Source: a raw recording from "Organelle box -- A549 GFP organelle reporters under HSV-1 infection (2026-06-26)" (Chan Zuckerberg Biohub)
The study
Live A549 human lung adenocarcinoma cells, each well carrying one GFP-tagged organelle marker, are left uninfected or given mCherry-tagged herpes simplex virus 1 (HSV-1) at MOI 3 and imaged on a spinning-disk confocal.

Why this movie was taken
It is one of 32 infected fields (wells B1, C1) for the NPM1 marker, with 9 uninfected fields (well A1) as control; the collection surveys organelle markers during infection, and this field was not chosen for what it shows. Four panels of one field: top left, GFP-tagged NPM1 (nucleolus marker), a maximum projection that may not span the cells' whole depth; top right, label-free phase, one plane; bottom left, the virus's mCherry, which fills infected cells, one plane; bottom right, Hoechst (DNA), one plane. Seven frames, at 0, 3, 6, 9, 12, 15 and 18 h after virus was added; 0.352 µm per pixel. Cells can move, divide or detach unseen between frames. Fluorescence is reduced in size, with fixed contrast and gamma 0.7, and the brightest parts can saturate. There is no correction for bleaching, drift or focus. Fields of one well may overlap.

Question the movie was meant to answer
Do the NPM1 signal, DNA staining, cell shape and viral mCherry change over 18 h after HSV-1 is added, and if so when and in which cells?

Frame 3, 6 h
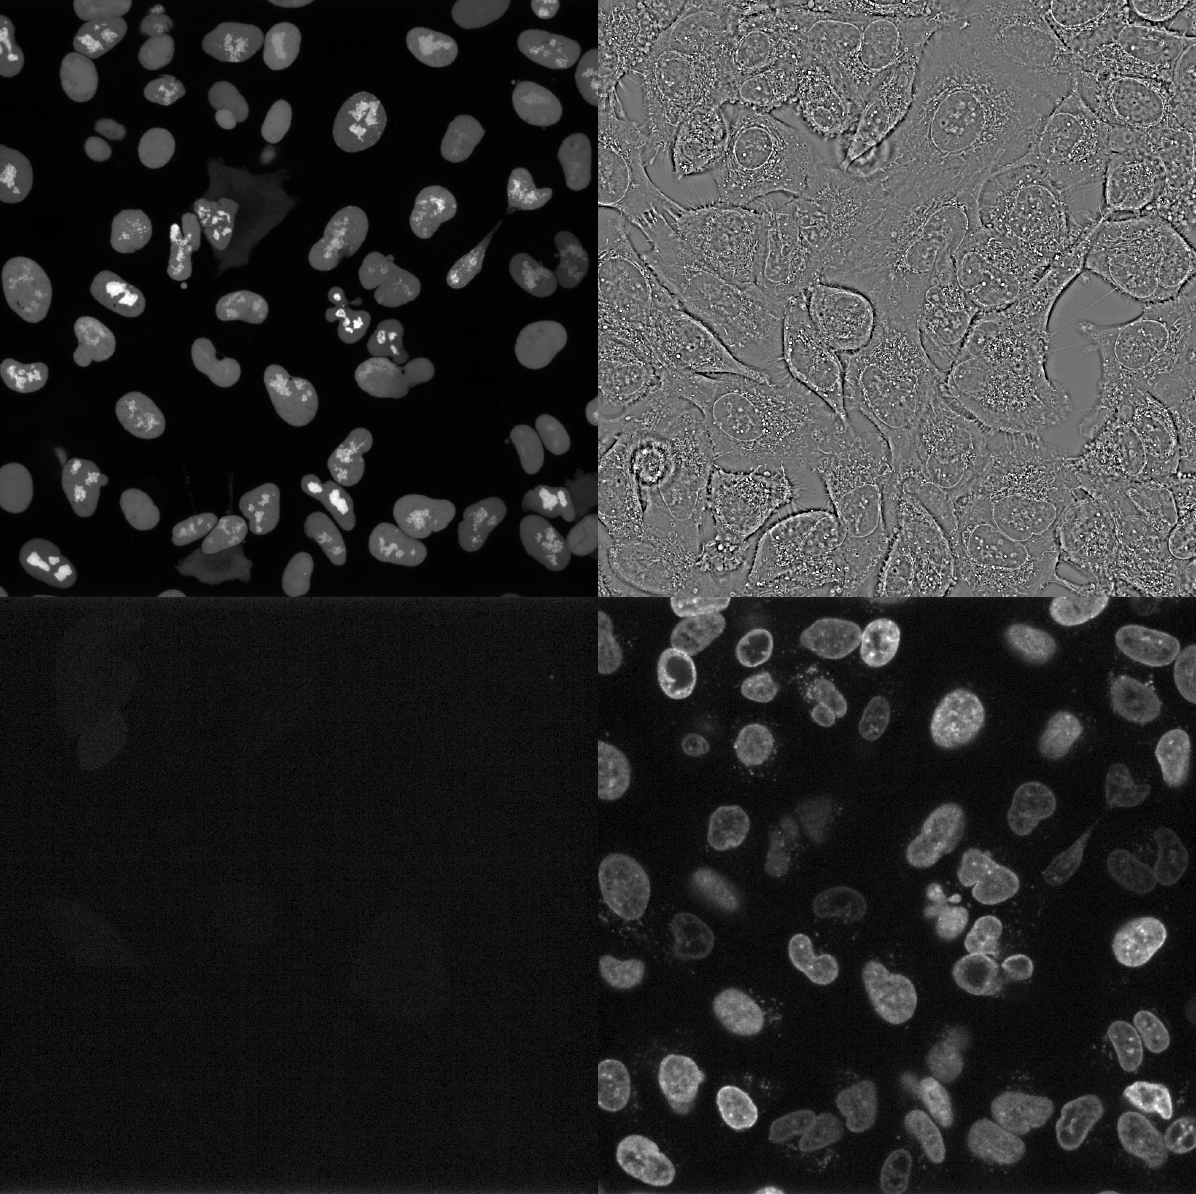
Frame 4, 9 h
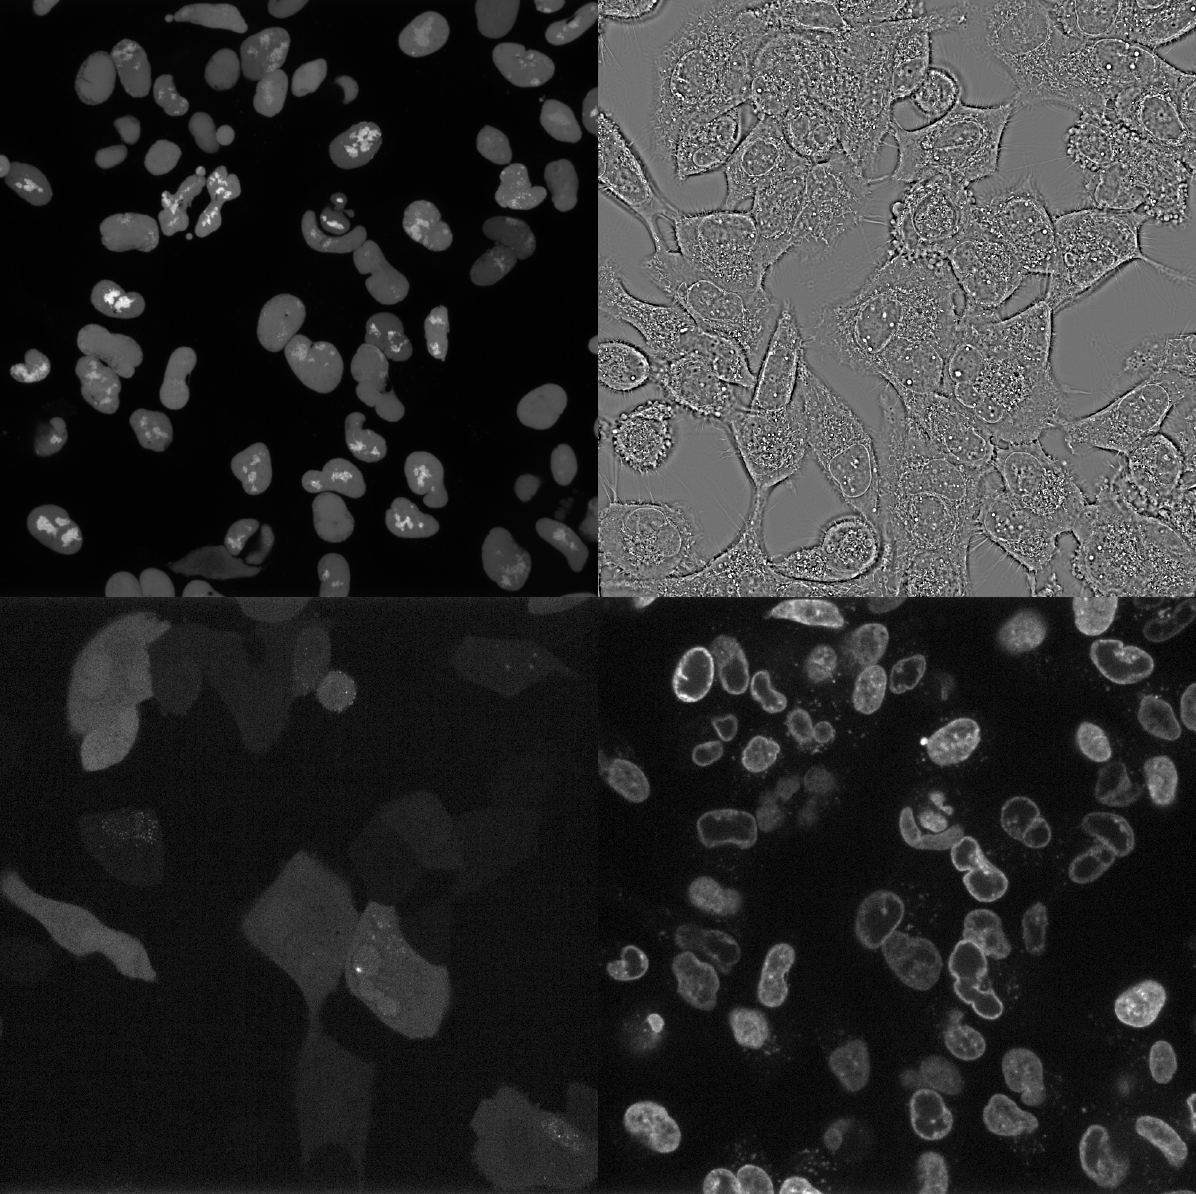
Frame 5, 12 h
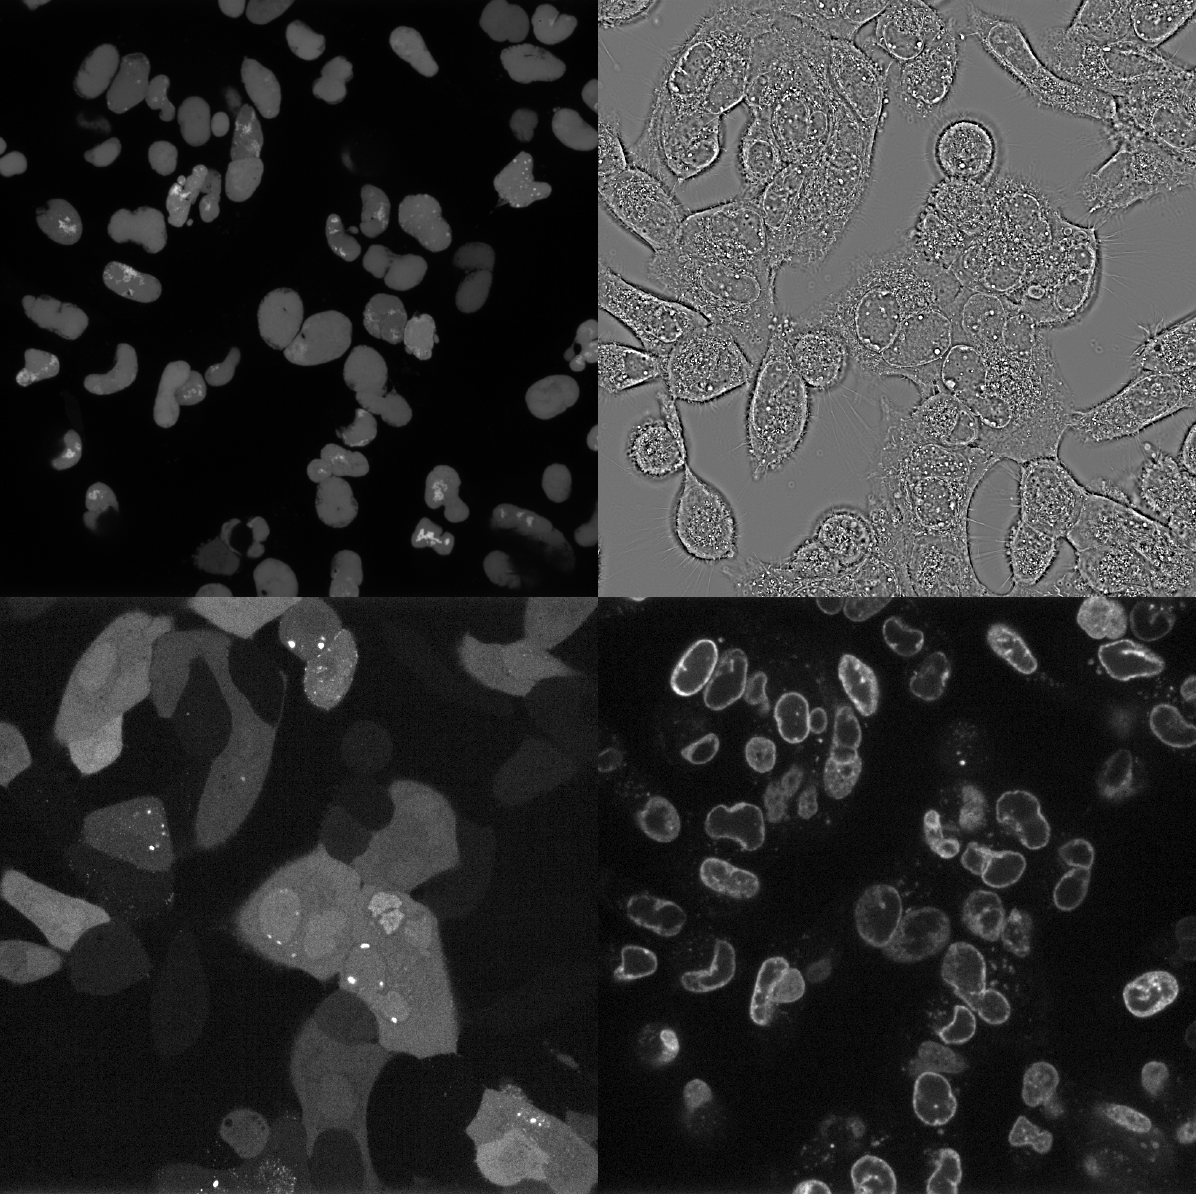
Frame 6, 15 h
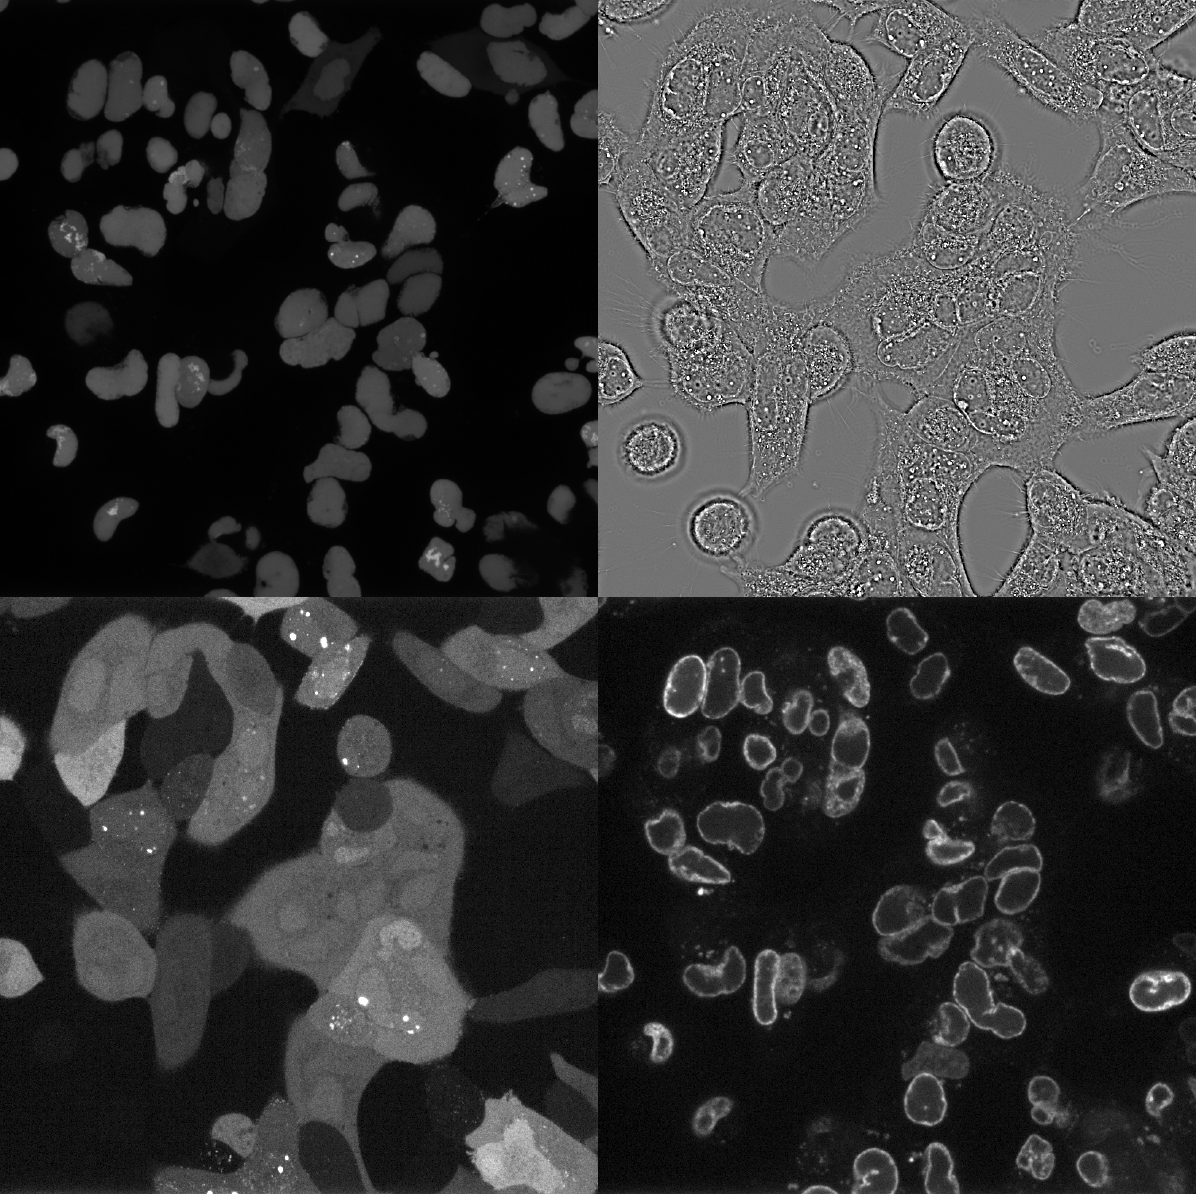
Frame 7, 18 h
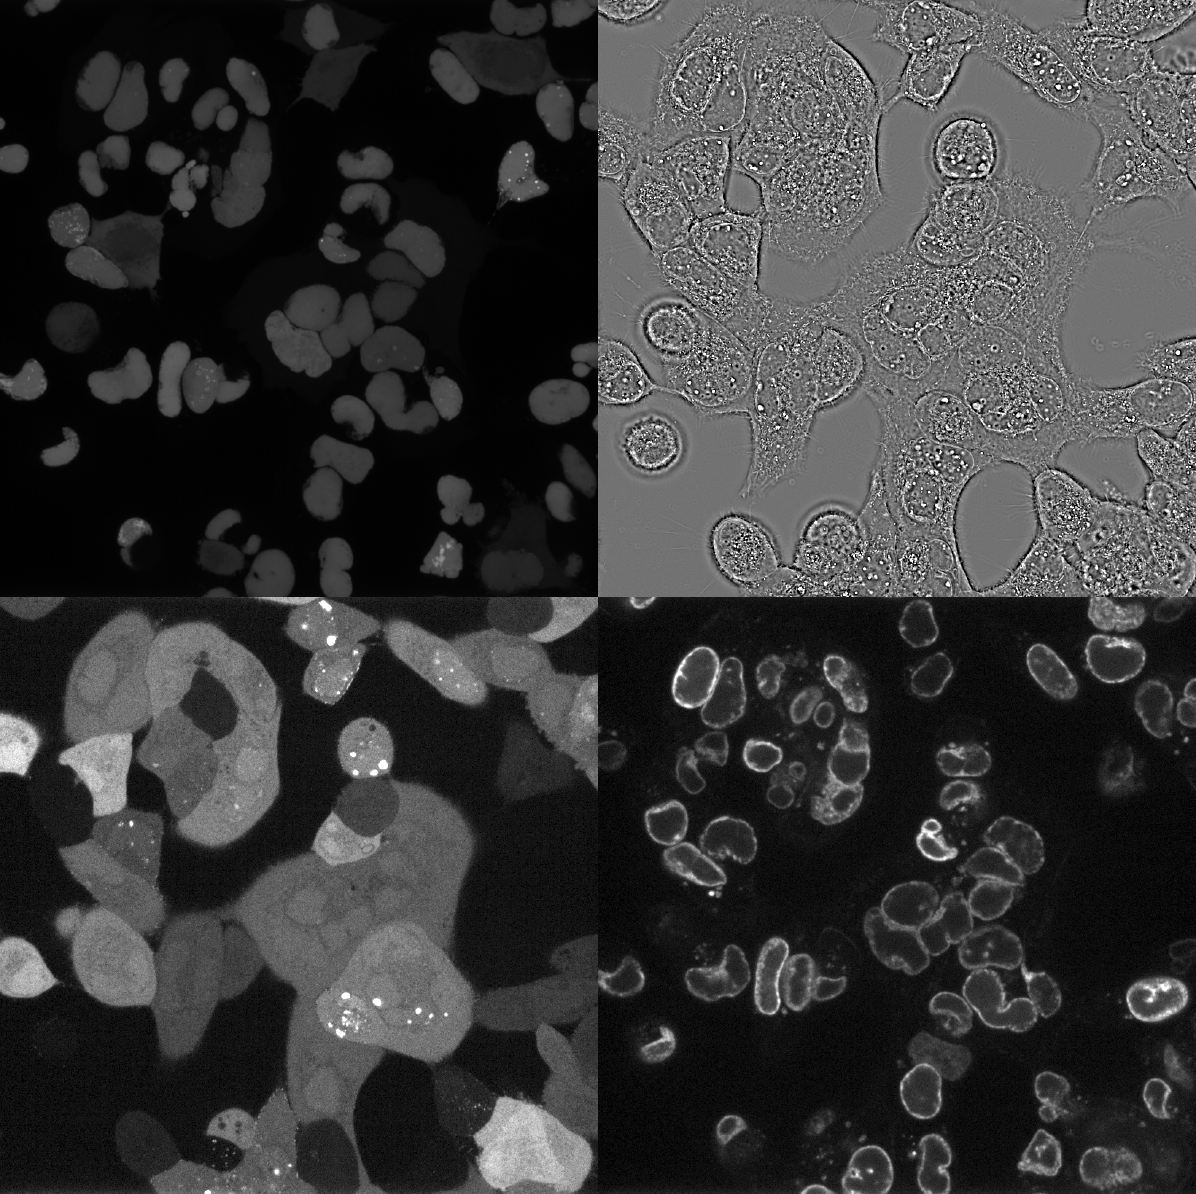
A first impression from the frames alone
NPM1 moves into the cytoplasm while the chromatin rim survives. NPM1 fills the cytoplasm of two cells at 15 h and at least four at 18 h, three of them with no nuclear excess, yet Hoechst still outlines the nuclei. Total envelope collapse would be expected to disturb the rim as well. Leaky pores, small ruptures or altered NPM1 transport could each explain it. It is a separate step from nucleolar dispersal, because most diffuse-NPM1 nuclei still retain the protein.

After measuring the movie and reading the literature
Nucleolar protein spills into cytoplasm late in infection
In three followed cells infected with herpes simplex virus 1, a tagged nucleolar protein left the nucleus and filled the cell body between 12 and 18 hours, while the DNA rim stayed visible and the cells kept their viral red protein; similar late cells were seen in three other infected movies, but how often this happens without infection was not properly compared.

NPM1 normally stays in the nucleus except in division. In this field it first leaves nucleoli and fills the nucleoplasm, and most nuclei stop there. Three cells were followed through a second step. In all three, black cytoplasm became filled with GFP while nuclear signal fell. The top cell reached N/C 2.2 at 15 h and about 1.2 at 18 h; the top-right cell about 6 and then 0.74; the left cell, fully nuclear at 15 h, was 0.64-0.68 at 18 h. All three kept a visible Hoechst rim and did not lose mCherry.

Late diffuse cells also appeared in three of three other infected movies, from two wells in all. Of 15 sites measured, nine came near or past equality, eight below 1 and five below 0.8. Those nine were chosen by outcome, without blinding, and six sites kept a nuclear excess.

The test that matters most, a per-cell rate against uninfected interphase cells, was not done. The automatic substitute did not separate the two. In two uninfected fields the cells checked in Hoechst were dividing or had small condensed nuclei with specks, but others were not checked. Diffuse cells with a dark nucleus were present at 0 h in three of four infected movies, so the end state is not unique to late infection; the followed transitions are separate from these.

Other results went against the reading. Ring measurement missed the left cell, and summed GFP fell, though both used faulty masks. mCherry fell 34% in one of seven cells, one cell drifted from 0.71 back to 0.96, and two of five 12-h cytoplasm patches were not black. Two late cells in another movie lack a clear rim.

The observation is confirmed, and its separateness from nucleolar dispersal is supported in the followed cells. The mechanism is untested. Dilated pores described at 12-16 h would explain quick exit. A plain leak should stop at equality, so the nuclear deficit hints at transport or exclusion, but a maximum projection compared with a single-plane mCherry could give such a deficit. Projection is unlikely to create the cytoplasmic filling. A Hoechst rim shows where chromatin lies, not that the envelope is whole, and early death remains possible.

The record reports no outcome. B23 redistribution and envelope impairment in HSV-1 are known. The remaining novelty is the live same-cell timing, not found in a limited search of open papers. An inert nuclear reporter with a death dye would decide.

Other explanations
Mitosis: the two uninfected regions checked in Hoechst showed a metaphase cell in other6 and, in other5, small condensed nuclei with specks and a metaphase cell. Against it in the 3 followed cells: one unpaired rimmed nucleus, no specks. About 3%.
Early regulated death or partial lysis: mCherry held in 5 of 7 cells but fell 34% in one, and some late cells are rounded. About 15%; no dye to test it.
The same state without infection: dark-nucleus diffuse cells at 0 h in 3 of 4 infected movies, and an uninfected cell at 0 h (other6, about x365,y222) with strong cytoplasmic GFP and one irregular specked nucleus, not checked in Hoechst. These show that the state is not unique to infection; they do not explain the followed transitions. About 10%.
Cell fusion: may cause the weak haze of syncytia.
Bleed-through: against it, mCherry-bright cells with black GFP cytoplasm and mCherry-faint cells with full GFP.
Projection: a maximum projection can lay a neighbour's cytoplasm over a nucleus, mix planes and distort N/C, and the stack may miss depth. It could produce the apparent N/C below 1. It is unlikely to create cell-shaped GFP where the same cell's cytoplasm had been black. 'Black' means below the display floor, and 3-h sampling hides the order of events.

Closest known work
Nearest opened: PMC6584977 (passages), electron microscopy of dilated nuclear pores and impaired envelope in HSV-1 Vero cells at 12-16 h; same virus and time window, no NPM1, no live cells. PMC3019417 (whole abstract): HSV-1 UL24 redistributes B23/NPM1; nucleolin spreads throughout the nucleus; no late nuclear exit there. What is left as new: live, same-cell timing of NPM1 leaving the nucleus late, with the Hoechst rim still visible.
PMC10535440 (passages): cites B23 redistribution; UL24 shuttles. PMC4704560 (passages): NPM1 binds HSV-1 US11. PMC3814595 (passages): review of viruses and nuclear pores. PMC5676043 (word search): live imaging of tagged host proteins in HSV-1, no match for NPM1 in the text; supplements not checked. PMC6930547 (word search): no match. Not opened, abstracts only: PMC5378911 and PMC6832731 (chromatin rim in HSV-1), PMC7575006 (NPM1 to cytoplasm in circovirus infection). The full B23-dispersal paper of 2011 cited in a check was not read and may show cytoplasmic B23.

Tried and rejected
Automatic rings: mixed in background and neighbours; contradicted the patches for LEFT and TOP, as reported. Summed GFP: merged or cut neighbours; no conservation claimed. Automatic cytoplasmic area: no separation of infected from uninfected. Unusable patches in a check: GFP 13.58 and mCherry 3.44 (cytoplasm patch fell on background); for the first cell the 15 h value was used. Earlier by-eye counts of 4-6 cells per movie were dropped in favour of measured cells, and the earlier mCherry range of 1.1-1.4 was too narrow (0.94-1.54).

